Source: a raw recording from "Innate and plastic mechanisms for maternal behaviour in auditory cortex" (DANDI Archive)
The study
Isolated mouse pups emit ultrasonic distress calls, and virgin females can learn to retrieve them while co-housed with a mother and litter. The authors imaged calcium in excitatory or inhibitory neurons of female auditory cortex during pure tones, pup calls and calls morphed in tempo, to ask how much call sensitivity is innate and how experience and oxytocin shape it.

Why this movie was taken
It is one of many recordings, not picked for its content and possibly uneventful. It shows left auditory cortex in vivo in mouse EV06 (C57BL/6), a pup-experienced, co-housed virgin female. Two-photon imaging of a calcium indicator (type not recorded) in excitatory neurons; a cell brightens as calcium rises with firing. Calls with changed inter-syllable intervals were played; the session label includes j5b, listed as a prototype call, but sound times are not stored. One grey panel, 232 frames, about 3.9 per second, 0-59.14 s, cut from raw frames 912-1145 of 2020. Running mean of 3 frames (0.8 s), light smoothing, fixed contrast, gamma 0.85, enlarged 1.5-fold. Brief events are blurred in time; motion and bleaching are uncorrected. Scale not recorded; the picture may be rotated or mirrored.

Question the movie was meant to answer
Do excitatory neurons change in brightness while tempo-morphed calls are played, and if so which cells and when?

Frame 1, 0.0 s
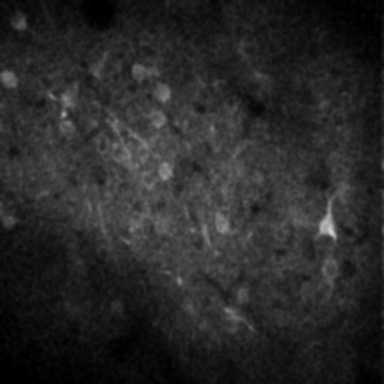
Excitatory neurons of the auditory cortex sit here in a felt of their own dendrites and axons, the neuropil, whose diffuse calcium signal fills the middle of the field. Dark round or elongated gaps are probably blood vessels or unlabelled cells. Sound reaches these neurons through thalamic and local cortical synapses. When a neuron fires, voltage-gated channels admit calcium and the indicator brightens within a fraction of a second, then fades over about one to several seconds, depending on the indicator and the number of spikes. Known work shows that auditory cortical responses are often sparse and kept brief by local inhibition, and that co-housing with pups can alter call tuning. The experiment asks whether this experienced female's cells still respond when the gaps between call syllables change.

At the start, most somata are dim. One pyramidal-shaped neuron stands out, its tapering body and apical dendrite bright, while the cell just beyond its base shows a ring with a darker nucleus, as expected when indicator stays in the cytoplasm. Several rounder somata look evenly filled, perhaps from indicator in the nucleus or strong expression. Short bright processes are dendrite or axon segments crossing the plane. A single frame cannot separate firing from high expression, so this is only a baseline for judging later changes.

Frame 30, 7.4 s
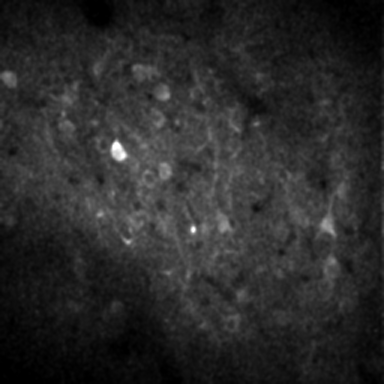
Two pyramidal neurons fire strongly in turn, and a third cell joins the first weakly, while most somata barely change, so activity is sparse. The neuron that was bright at the start dims by 1.3 s, brightens strongly to about 2.8 s and has lost most of that rise by 4.9 s. Its brightness therefore reflects firing at least in part. A neuron below the neuropil, with a tapering process, rises modestly at the same time, peaking at 2.3 s. The diffuse neuropil also brightens by about 6-10% around 2.0-2.3 s and falls back within a second, so a brief input to many fibres is possible, though a common optical change is not excluded.

Another neuron, indistinguishable from neuropil at 3.6 s, lights up by 4.9 s through its soma, apical dendrite and nearby basal branches. It probably fired a burst, with spikes spreading back into the dendrites and opening calcium channels there. By 6.1 s the dendrites have largely faded, while the soma is still bright at 7.4 s. Thin processes, with more membrane per volume, typically clear calcium faster.

A compact spot at the neuropil margin flares near 5.9 s and another nearer the middle by 7.4 s, perhaps dendrite segments or axon swellings. Without sound times, call-evoked and spontaneous firing cannot be separated.

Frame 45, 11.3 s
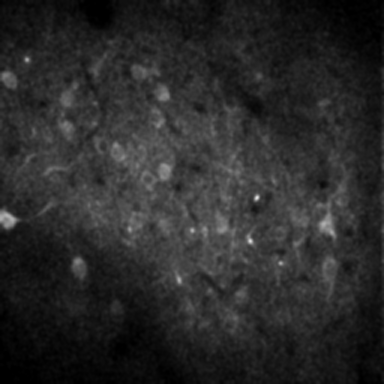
Firing passes to other single neurons rather than spreading through the population. A cell in the dim region, barely visible at 7.4 s, lights up by 8.2 s, peaks near 8.7 s and then fades over several seconds. At almost the same time a neuron in the upper left neuropil, which had been bright at the start and had dimmed, brightens again with its short processes, peaking near 8.7 s. As both fade, a neuron at the left edge rises from about 10.2 s and is bright by 11.3 s. Its tapering process lines up with a bright segment farther into the neuropil, probably one dendrite that leaves the plane and re-enters, carrying calcium from back-propagating spikes.

The neuron that burst at 4.9 s sinks slowly to a dim ring, its nucleus again darker than its cytoplasm. Several seconds of decay suggest further spikes or a large calcium load.

The compact spot at the neuropil margin flares a second time near 9.2 s, a few seconds after its first, as expected of a dendrite or axon segment of one recurrently active cell. Other separate spots appear by 11.3 s, perhaps boutons or dendrites of cells outside the plane. Most somata stay steady. The staggered onsets show no shared, time-locked response across the population, though different cells could prefer different calls.

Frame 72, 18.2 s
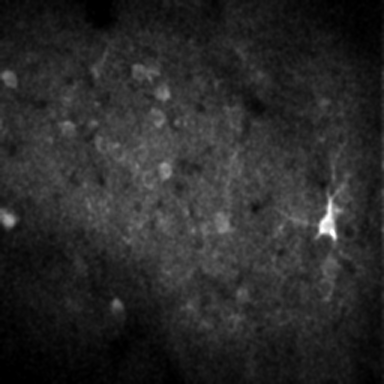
The pyramidal neuron that was active at the start fires again, after several other cells have taken brief turns. Around 11.8-12 s a set of oblique dendrites beside it lights up, together with a slow rise in a faint round soma next to it, which may own them. The neuron below the neuropil with the tapering process then rises from 12.0 to 12.8 s, about 10.3 s after its first event, and a bundle of parallel neurites near the pyramidal neuron flares with it by 13.3 s. A long neurite below the neuropil flares near 15.6 s. A second dim-region cell, not the one active at 8.7 s, peaks at 17.2 s.

At 16.4-16.9 s a compact, angular body beside the pyramidal neuron's apical trunk becomes bright while the pyramidal soma stays dim. It is already fading when the pyramidal soma rises after 17.4 s, so it is more likely a neighbouring cell than local calcium in that trunk. By 18.2 s calcium fills the pyramidal soma, forking apical dendrite and basal dendrites, as a burst that back-propagates would do.

The left-edge neuron rises again at 13.8-14.6 s, so repeated spiking keeps it bright, whereas the isolated spots were gone within about two seconds. Activity remains sparse and staggered.

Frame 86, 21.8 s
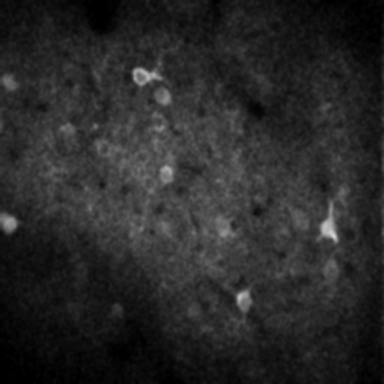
The pyramidal neuron's burst reaches its fullest extent at 18.7 s, when calcium fills the soma, the forked apical dendrite and long, branching basal dendrites. The thin branches are mostly dark again by 20.0 s, whereas the soma and proximal apical trunk dim gradually and remain bright at 21.8 s. This repeats the faster dendritic clearance seen after the 4.9 s burst and fits back-propagating spikes that have ended or become rarer. The diffuse neuropil is about 8-11% brighter around 20 s and falls back by 21.5 s, as it briefly was near 2 s, without a matching rise in most somata.

Three widely separated neurons then switch on between 21.2 and 21.8 s. One brightens as a sharp ring around a dark nucleus, with calcium also in its adjoining process; a lower cell lights up through its soma and short tapering processes; and the left-edge neuron, which had dimmed, rises again. The tissue makes its largest sideways shift of the recording so far at this moment, but the three rises remain after that shift is allowed for, and most neighbours stay steady. Onsets this close could come from shared input such as a call, but coincidence is equally possible without sound times, and time averaging hides which fired first.

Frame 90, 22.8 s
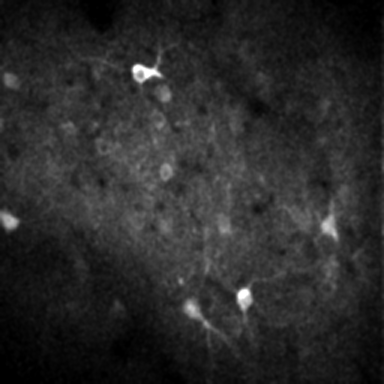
The neurons that had just switched on keep firing, and another joins them, making this the tightest cluster of activity so far. Calcium climbs steeply in the ring cell and the lower cell from 21.8 to 22.3 s, and by then thin dendrites extend from each, as expected if a burst back-propagates into the branches. The left-edge neuron peaks with them at 22.5 s. In the lower cell one branch is already fading at 22.8 s while its soma stays bright, again fitting faster dendritic clearance. The ring cell's nucleus remains darker than its very bright cytoplasm.

The neuron beside the lower cell is faint at 22.0 s and fills through its soma and forking process by 22.8 s. This is the same tapered neuron that rose near 2.0 and 12.3 s, so its three onsets are each about 10.3 s apart, and the parallel neurites near the pyramidal neuron reappear with it. It follows the lower cell by roughly half a second or more, too slow for a single direct synaptic relay. Its own regular timing fits a separate, recurring input better, perhaps a repeated sound, though three events could still be chance. Recruitment stays sparse, and without sound times a call response cannot be claimed.

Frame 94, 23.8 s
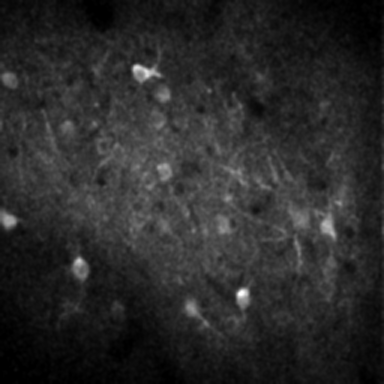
The dim-region neuron that fired at 8.7 s fires again as the cluster winds down, and a faint neuron beside the right-hand pyramidal cell lights up with a set of dendrites. The dim-region cell is faint at 23.0 s and climbs steadily to a bright ring around a darker nucleus by 23.8 s. A small patch of fine processes beyond its base also appears, perhaps its own dendrites. Meanwhile the ring cell, the lower cell and its neighbour lose their thin branches first and keep bright somata, the clearance order seen in earlier bursts.

From about 23.6 s, short segments brighten on both sides of the neuropil. Near the pyramidal neuron they repeat the oblique pattern seen at 12 s. Several converge on the faint round soma beside that neuron, which has risen since about 23 s, so these are probably its dendrites, filled by back-propagating spikes; other segments may belong to cells outside the plane. A slight focal shift could still add to the finest segments, but it would not raise one soma steadily while its neighbours stay level. The cells active since 21.2 s could share an input, though their onsets are spread over about two seconds.

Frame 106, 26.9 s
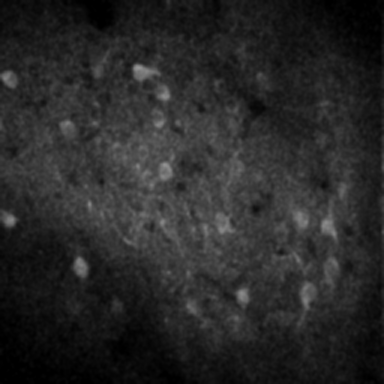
The cluster of activity winds down without recruiting a wider population, and then one new neuron fires. The ring cell, the lower cell and its neighbour dim steadily from 23.8 s. The dim-region cell stays bright to about 24.6 s before fading, while its nearby fine processes are nearly gone by 24.8 s. Its nucleus, like the ring cell's, no longer looks clearly darker by 26.9 s. The cytoplasmic signal may be falling faster than a slower nuclear one, or the plane may have shifted slightly.

The forked neurites near the right-hand pyramidal neuron hold through 24.8 s and largely vanish by 25.9 s. The faint soma on which they converge reaches its peak near 24.8 s and is still raised at 25.9 s, so soma and branches follow the usual order, dendrites clearing first. That favours a burst in this one neuron over refocusing, although branches from cells outside the plane may contribute.

Between 26.4 and 26.9 s, a neuron below that pyramidal cell lights up in its soma, a tapering process and a segment on the opposite side, probably a burst reaching its dendrites. Its onset, over two seconds after the cluster, again fits sparse, staggered firing.

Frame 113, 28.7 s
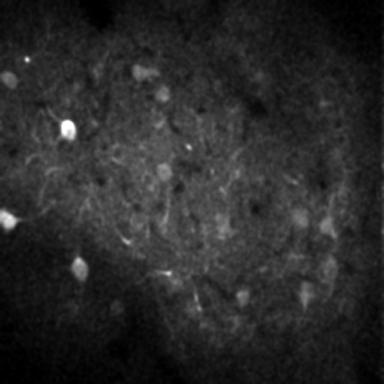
Calcium now shifts to the left side of the field, where one neuron produces one of the strongest responses so far and two others follow. Its rounded soma is dim through 27.4 s, rises by 27.6 s and is intensely bright by 28.2 s, along with a thin process, so it probably fired a burst. Curved branches nearby appear by 28.2 s and may be its basal dendrites, though their connections are not visible. The left-edge neuron begins to rise at about 27.9 s and is very bright by 28.7 s, as calcium fills the process entering the neuropil. The dim-region neuron, still fading from its burst near 24 s, turns up again from 28.4 s, a renewed bout of spiking.

A long neurite at the neuropil margin began rising by about 27.1 s, before these somata, and is fading by 28.7 s. It therefore probably belongs to another cell, or carries local dendritic calcium. Compact spots and short segments flare between about 27.6 and 28.7 s, while the neuron that lit up at 26.9 s dims. Several somata soften slightly, so a focal shift may reveal some fine processes but cannot explain the large somatic rises. The activity is clustered but staggered, with most somata not joining in; shared input is possible.

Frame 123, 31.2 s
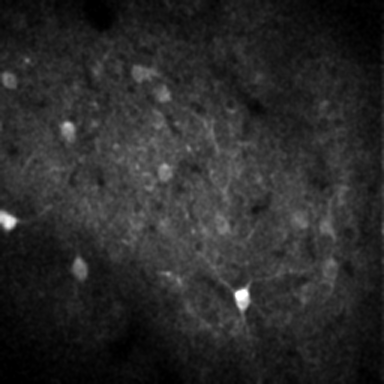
The left-sided cluster winds down into a short lull, then the lower cell of the 22 s cluster fires a second strong burst from below the neuropil. The rounded soma dims steadily from 28.7 s, and the compact spots and most short neurites fade by 30.0-30.5 s. One segment at the neuropil margin fades more slowly and remains faintly visible. The neuron that lit up at 26.9 s is nearly lost in background by 31.2 s.

The new burst begins between 30.2 and 30.7 s. By 31.2 s calcium fills the soma, two long dendrites running into the neuropil and a shorter process on the opposite side, as expected if back-propagating spikes carry calcium into the arbor. The neighbour that joined it at 22.5 s does not rise with it this time.

The left-edge neuron dips near 30.4 s and then rises again by 31.2 s, and its process, lost during the lull, is visible again, as expected from renewed firing. Forked neurites in the neuropil also reappear, but the tissue looks softer around 30.0 s, so some of this return could be refocusing. Refocusing cannot explain the large somatic rise.

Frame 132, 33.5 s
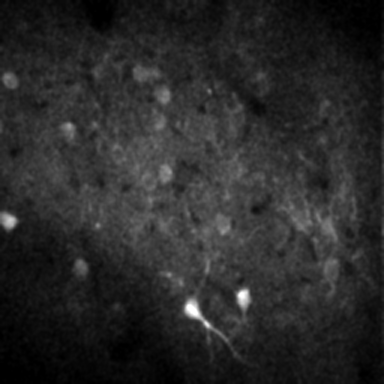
The burst below the neuropil winds down, and its tapered neighbour then fires its own strong burst about two seconds after the first began. The first neuron's two long dendrites fade through 32.3 s and are almost gone by 32.8 s, while its soma stays bright, repeating the dendrite-first clearance. The neighbour is lost in background at 32.3 s, appears with its thick process at 32.8 s and is intensely bright by 33.3 s. Calcium fills a trunk that forks away from the neuropil and a thinner dendrite entering it, probably carried there by back-propagating spikes.

This is the neighbour's fourth event, after those near 2.0, 12.3 and 22.5 s, each separated by about 10.3 s, and its strongest. It keeps that beat whether or not the first cell fires, which argues against drive from that cell and suggests a recurring input of its own, perhaps a repeated sound. The parallel neurites near the right-hand pyramidal neuron reappear by 33.5 s, as they did with its last two events, so they probably share that input, or belong to a cell that does; a focal shift would not be expected to recur in step.

The neurite at the neuropil margin brightens by 31.7-32.0 s, before this neuron, and fades as it rises, so it probably belongs to another cell. Most somata remain steady.

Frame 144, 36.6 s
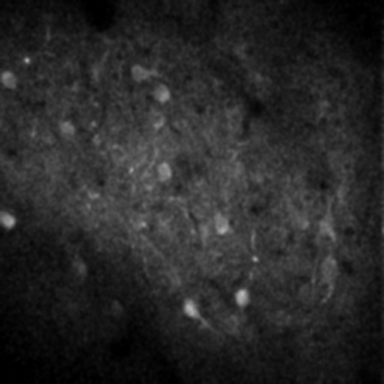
The two bursting neurons below the neuropil clear calcium while one neuron inside the lower neuropil fires briefly. In the more recently active of the pair, the thin dendrite entering the neuropil is lost by about 34.6 s and the forked trunk fades toward its base, but the soma stays bright, again clearing dendrites first. The new neuron is dim at 33.5 s, forms a bright ring around a dark nucleus by 34.1 s and peaks near 34.6 s. It drops sharply by 35.1 s, so probably only a short burst. A small plane shift may add to that drop, since its nucleus also stops looking dark.

The processes near the right-hand pyramidal neuron fade after 34.1 s. A long straight neurite nearby brightens by 35.1-35.6 s and weakens by 36.6 s. A beaded process above the rounded bursting cell appears by 35.6 s as that soma dims, so it is more likely another cell's axon or dendrite. Firing remains staggered.

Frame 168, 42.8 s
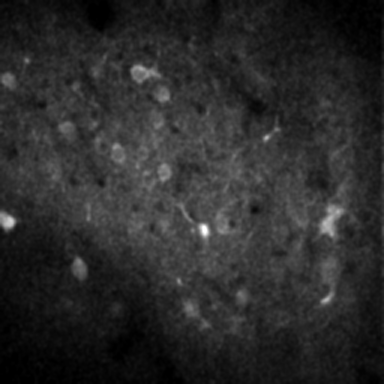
The right-hand pyramidal neuron fires one of the strongest bursts so far, then single neurons elsewhere take turns. Between 36.6 and 37.6 s calcium fills its soma, forked apical dendrite and a branching side dendrite, probably carried there by back-propagating spikes. The side branch is nearly gone by 38.7 s, while the soma dims over several seconds, again clearing thin dendrites first. A hooked process beyond the cell at its base brightens twice, near 38 and 41.5 s; its second rise comes without a pyramidal burst, so it probably belongs to another cell.

The left-edge neuron rises again from about 38.7 s. The left-neuropil neuron that burst at 4.9 s follows by 39.7 s, more weakly and briefly, as a ring around a dark nucleus. The dim-region cell active at 8.7, 24 and 28.9 s rises by 40.7 s. By 42.8 s a compact body with a curved process is intensely bright, perhaps a small slice of a soma or a thick dendrite, and the ring cell of the 22 s cluster brightens modestly with its process.

At 42.8 s the angular body beside the pyramidal neuron's apical trunk, last bright near 16.6 s, lights up again, giving the pair an irregular joint outline. A brief rise in the same place with its own timing indicates a neighbouring cell rather than refocusing. Onsets stay staggered, with no population-wide response.

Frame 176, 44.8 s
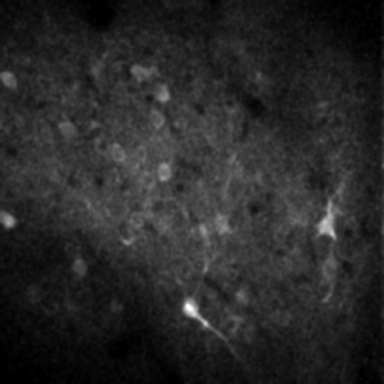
The tapered neuron below the neuropil fires while the cells and neurites active at 42.8 s wind down. Its soma and thick outward process rise from about 42.6 s, change little from 43.5 to 44.0 s, then climb again by 44.5-44.8 s, which suggests two bouts of spiking. The first bout falls about 10.3 s after its previous event, continuing the regular spacing seen since 2 s, and its partner beside it stays silent. By 44.8 s calcium extends far along the outward process, and a thin neurite enters the neuropil on the other side, probably this cell's dendrite carrying back-propagating spikes.

That thin neurite runs toward the compact body, which loses most of its signal by 44.0 s as the soma rises, so the two probably belong to different cells. A curved neurite at the neuropil margin brightens by 44.0-44.5 s and is already fading at 44.8 s.

The angular body beside the right-hand pyramidal neuron peaks near 43.3 s and fades by 44.0-44.5 s, so the triangular soma and apical trunk stand out alone again. The pyramidal soma then rises slightly by 44.8 s, perhaps from a few spikes. Most other somata stay steady.

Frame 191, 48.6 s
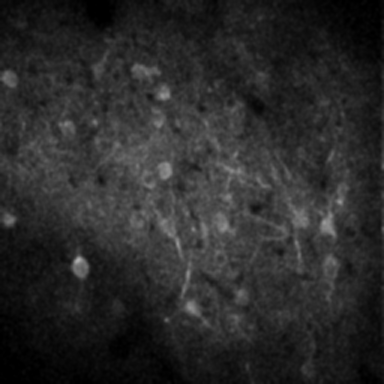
The burst below the neuropil winds down into a lull, and then many neurites light up together. The bursting neuron loses its thin neuropil dendrite by 45.6 s, then its outward process fades toward a soma that dims more slowly, again clearing dendrites first.

Between 47.4 and 48.1 s, calcium signal appears in a long two-segment process passing close to that soma, a bent neurite, and several oblique and parallel branches. The branches near the right-hand pyramidal neuron repeat the pattern seen near 12 and 24 s, and the faint soma on which they converge rises with them, as it did near 24 s. They are therefore probably this neuron's own dendrites, filled by back-propagating spikes in a third burst. A pattern that returns with its soma fits firing better than a focal shift, although small shifts may sharpen the thinnest branches. The two-segment process probably belongs to another cell, since the nearby bursting soma does not rise.

The dim-region neuron turns up again between 47.9 and 48.6 s, overlapping with these dendrites. The overlap resembles that near 23.8 s, when both also rose within about a second. Shared input is possible, but the dim-region cell has also fired without them.

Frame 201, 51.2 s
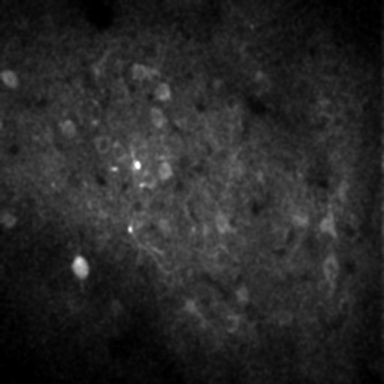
The neuron in the dim region completes its burst, and dendrites inside the left neuropil then light up without an obvious soma. The dim-region neuron brightens steeply by 49.2 s, when calcium also shows in thin processes at opposite ends of its soma. These have mostly faded by 49.9 s while the soma stays bright to 51.2 s, which supports the earlier reading of real firing and again fits dendrites clearing first. The two-segment process and the branches near the right-hand pyramidal neuron fade by 49.4-49.9 s.

Two compact spots appear by 50.4 s. One intensifies through 51.2 s and gains a short process, while another spot lights up nearby. By 51.2 s a separate spot at the neuropil margin is joined to a thin, branching neurite. The spots are probably dendrites crossing the plane steeply, perhaps filled by back-propagating spikes from cells outside it, though axon swellings or local dendritic events are possible. Nearby somata change little, so refocusing alone is unlikely, and a shared source remains unproven.

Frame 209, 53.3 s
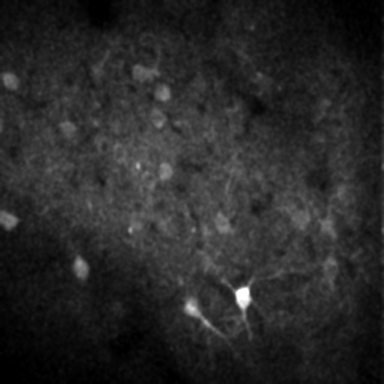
The lower cell of the pair below the neuropil fires one of the strongest bursts of the recording, and its tapered neighbour follows about a second later. The first soma is faint at 51.5 s, rises by 52.0 s and is intensely bright by 52.5 s. Calcium then fills two dendrites entering the neuropil and a shorter opposite process, probably carried by back-propagating spikes. By 53.3 s the far part of one dendrite is already weakening while the soma stays bright. The neighbour rises at 52.9-53.3 s with its thick outward process.

The pair has now fired in this order three times, after 22 and 31-33 s, but with lags from about half a second to two seconds. The neighbour's timing is the regular part: its onset is again about 10.3 s after the last, the sixth in a row, and it kept this beat near 2, 12 and 43 s when the lower cell was silent. The shared order is therefore weak evidence that one drives the other. A recurring input to the neighbour, with the lower cell firing independently or only sometimes joining, explains it better.

The left-edge neuron also rises from about 52.9 s. The earlier compact spots fade; the one at the neuropil margin outlasts its thin branches, as expected if it is a thicker stretch of dendrite. Most other somata hold steady.

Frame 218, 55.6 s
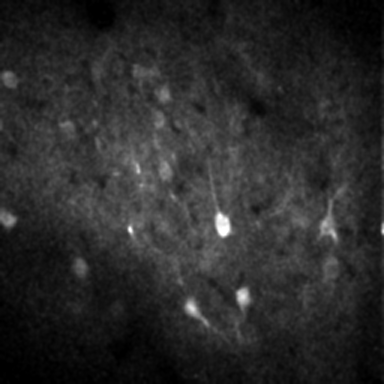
The pair below the neuropil winds down, and firing passes to a neuron inside the lower neuropil and, almost at once, to two cells farther right. The lower cell's two long dendrites are lost by 53.8 s while its soma dims slowly, again dendrites first. Its neighbour brightens further to about 54 s. A short segment on its neuropil side rises with it and fades by 55.6 s, so it is probably a dendrite of that cell re-entering the plane.

Parallel neurites near the right-hand pyramidal neuron flare at 53.8-54.3 s and largely fade by 54.8 s, before that soma rises. They have now accompanied the tapered neighbour four times, near 13, 23, 33.5 and 54 s, so they probably receive the same recurring input or belong to one cell that does. The compact spot at the left neuropil margin brightens again by 54.8 s with its thin branches, which supports a recurrently active dendrite.

The lower-neuropil neuron, dim at 54.8 s, is a ring at 55.3 s and intensely bright at 55.6 s, with calcium along a thin apical dendrite. A cell cut off by the right edge and the right-hand pyramidal soma with its forked trunk also brighten by 55.6 s. Three onsets within about half a second could reflect shared input, but their order cannot be resolved through the time averaging.

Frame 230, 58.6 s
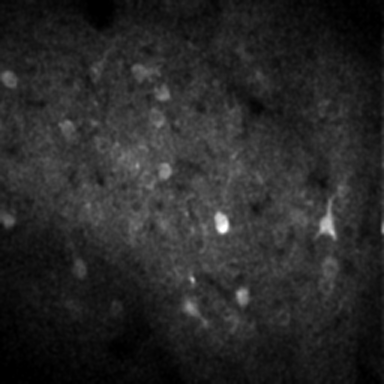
The right-hand pyramidal neuron's burst reaches its full extent within about half a second of the lower-neuropil neuron's. By 56.1 s calcium fills its soma, forked apical trunk and long side dendrite, while the other cell shows its apical dendrite and, below the soma, a thin process that is probably basal. These branches are weaker at 56.6 s and nearly gone by 57.1 s, yet both somata dim gradually and stay bright at 58.6 s, again clearing dendrites first. The cell at the right edge, which rose with them, fades over the same period.

The same side dendrite filled at 37.6 s, so strong bursts recruit this branch repeatedly. The pyramidal neuron's burst onsets, near 1.8, 17.6, 36.9 and 55.4 s, are spaced by about 16, 19 and 18 s. They are less regular than the 10.3 s beat of the tapered neuron below the neuropil and do not fall at a constant point within it, so the two cells probably do not follow the same recurring event.

The pair below the neuropil keeps dimming, and the left neuropil spots fade by about 57.1 s. A compact spot near the pair appears at 58.6 s, perhaps a dendrite segment. Most somata stay steady, so recruitment remains sparse.

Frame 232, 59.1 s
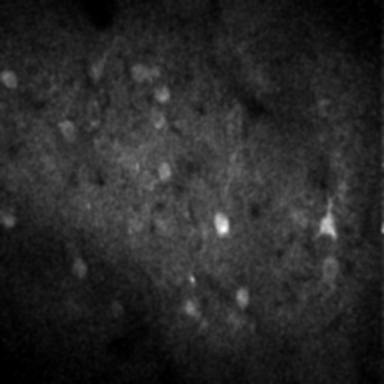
No new neuron fires in this last half second, and the earlier bursts are still being cleared. The lower-neuropil neuron dims but stays the brightest cell more than three seconds after its burst. The right-hand pyramidal soma also keeps its calcium signal, so somatic clearance remains slow or a few further spikes are sustaining it. The compact spot near the pair below the neuropil weakens but has not gone.

By 59.1 s the pyramidal neuron's apical trunk looks shorter and the outward process of one of the pair breaks up, while a faint neurite above the lower-neuropil cell and a process in the upper neuropil become clearer. These mixed changes, without somatic rises, fit a small focal shift, with continuing clearance, better than new firing.

Over the minute, individual excitatory neurons clearly changed in brightness, many repeatedly, but sparsely and mostly at staggered times. One cell was different: the tapered neuron below the neuropil began an event every 10.3 s or so, six times running. Such regularity is what a response to a sound repeated on a fixed schedule would look like, but without sound times neither it nor any other burst can be assigned to a call or tempo.

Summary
Excitatory neurons of the auditory cortex receive sound-driven and local synaptic input. When they spike, calcium enters through voltage-gated channels and the indicator brightens. Over the minute, these neurons fired sparsely and mostly in turn, while most somata changed little; the diffuse neuropil rose only briefly, by about 6-11%, near 2 and 20 s. One cell was regular: the tapered neuron below the neuropil began an event near 2, 12, 22, 33, 43 and 53 s, at intervals of 10.0-10.5 s. Parallel neurites near the right-hand pyramidal neuron flared with it at four of these times. The right-hand pyramidal neuron burst near 2.8, 18.7, 38 and 56 s. The tightest cluster came at 21.2-24 s, when five neurons in different places fired, joined by a faint neuron beside the pyramidal cell. Left-sided cells followed at 27.6-28.9 s, and three cells fired within half a second near 55.6 s. In the stronger bursts, calcium filled the dendrites, probably through back-propagating spikes, and left thin branches within about a second or two while somata stayed bright for several seconds. This agrees with slower calcium kinetics in soma than dendrite in other cortex [PMC6974354]. Small focal shifts probably added to a few thin neurites but cannot explain the large somatic rises.

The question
The movie answers partly. Excitatory neurons do change in brightness: the ring cell, the lower cell and its tapered neighbour are bright at 22.8 s but dim at 0.0 s, the pair below the neuropil is bright at 33.5 s, a dim-region cell at 48.6 s, and the lower-neuropil cell at 59.1 s. The right-hand pyramidal neuron's bursts near 18.7, 38 and 56 s show repeated activity in one cell. The best candidate for a sound response is the tapered neuron. In another recording of the same field, it again fired about every 10.2 s and at the same point in a 40-frame cycle counted from the start of the recording, as expected if sounds were played on a fixed schedule. That schedule is inferred, not recorded, so which call or tempo acted, and whether the changing size of its response reflects tempo, cannot be told. Most other cells showed no such locking, and there was no population-wide response; sparse, cell-specific tuning is not excluded.

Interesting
1. The tapered neuron kept a 10.2-10.3 s beat across two recordings of the same field, while its rises varied severalfold. Confidence that something recurring drives it is high; that it is a call is moderate. Recover the sound log and sort its responses by inter-syllable interval.

2. The pair below the neuropil fired in the same order near 22, 31-33 and 52-53 s, yet the tapered neuron also kept its beat near 2, 12 and 43 s with its partner silent. The order therefore probably does not show one driving the other. Confidence is moderate. Test lags against shuffled partner onsets across all 2020 frames.

3. One set of oblique dendrites beside the right-hand pyramidal neuron lit up near 12, 24 and 48 s, the last two with a clear rise in the faint soma on which they converge. They are probably one neuron's arbor, partly in the plane. Other spots, notably at 50.4-51.2 s, flared without a visible soma and may be dendrites of cells outside it, or local dendritic events. Confidence is low for those. Fast volumetric imaging with sparse labelling would show whether their somata fire.

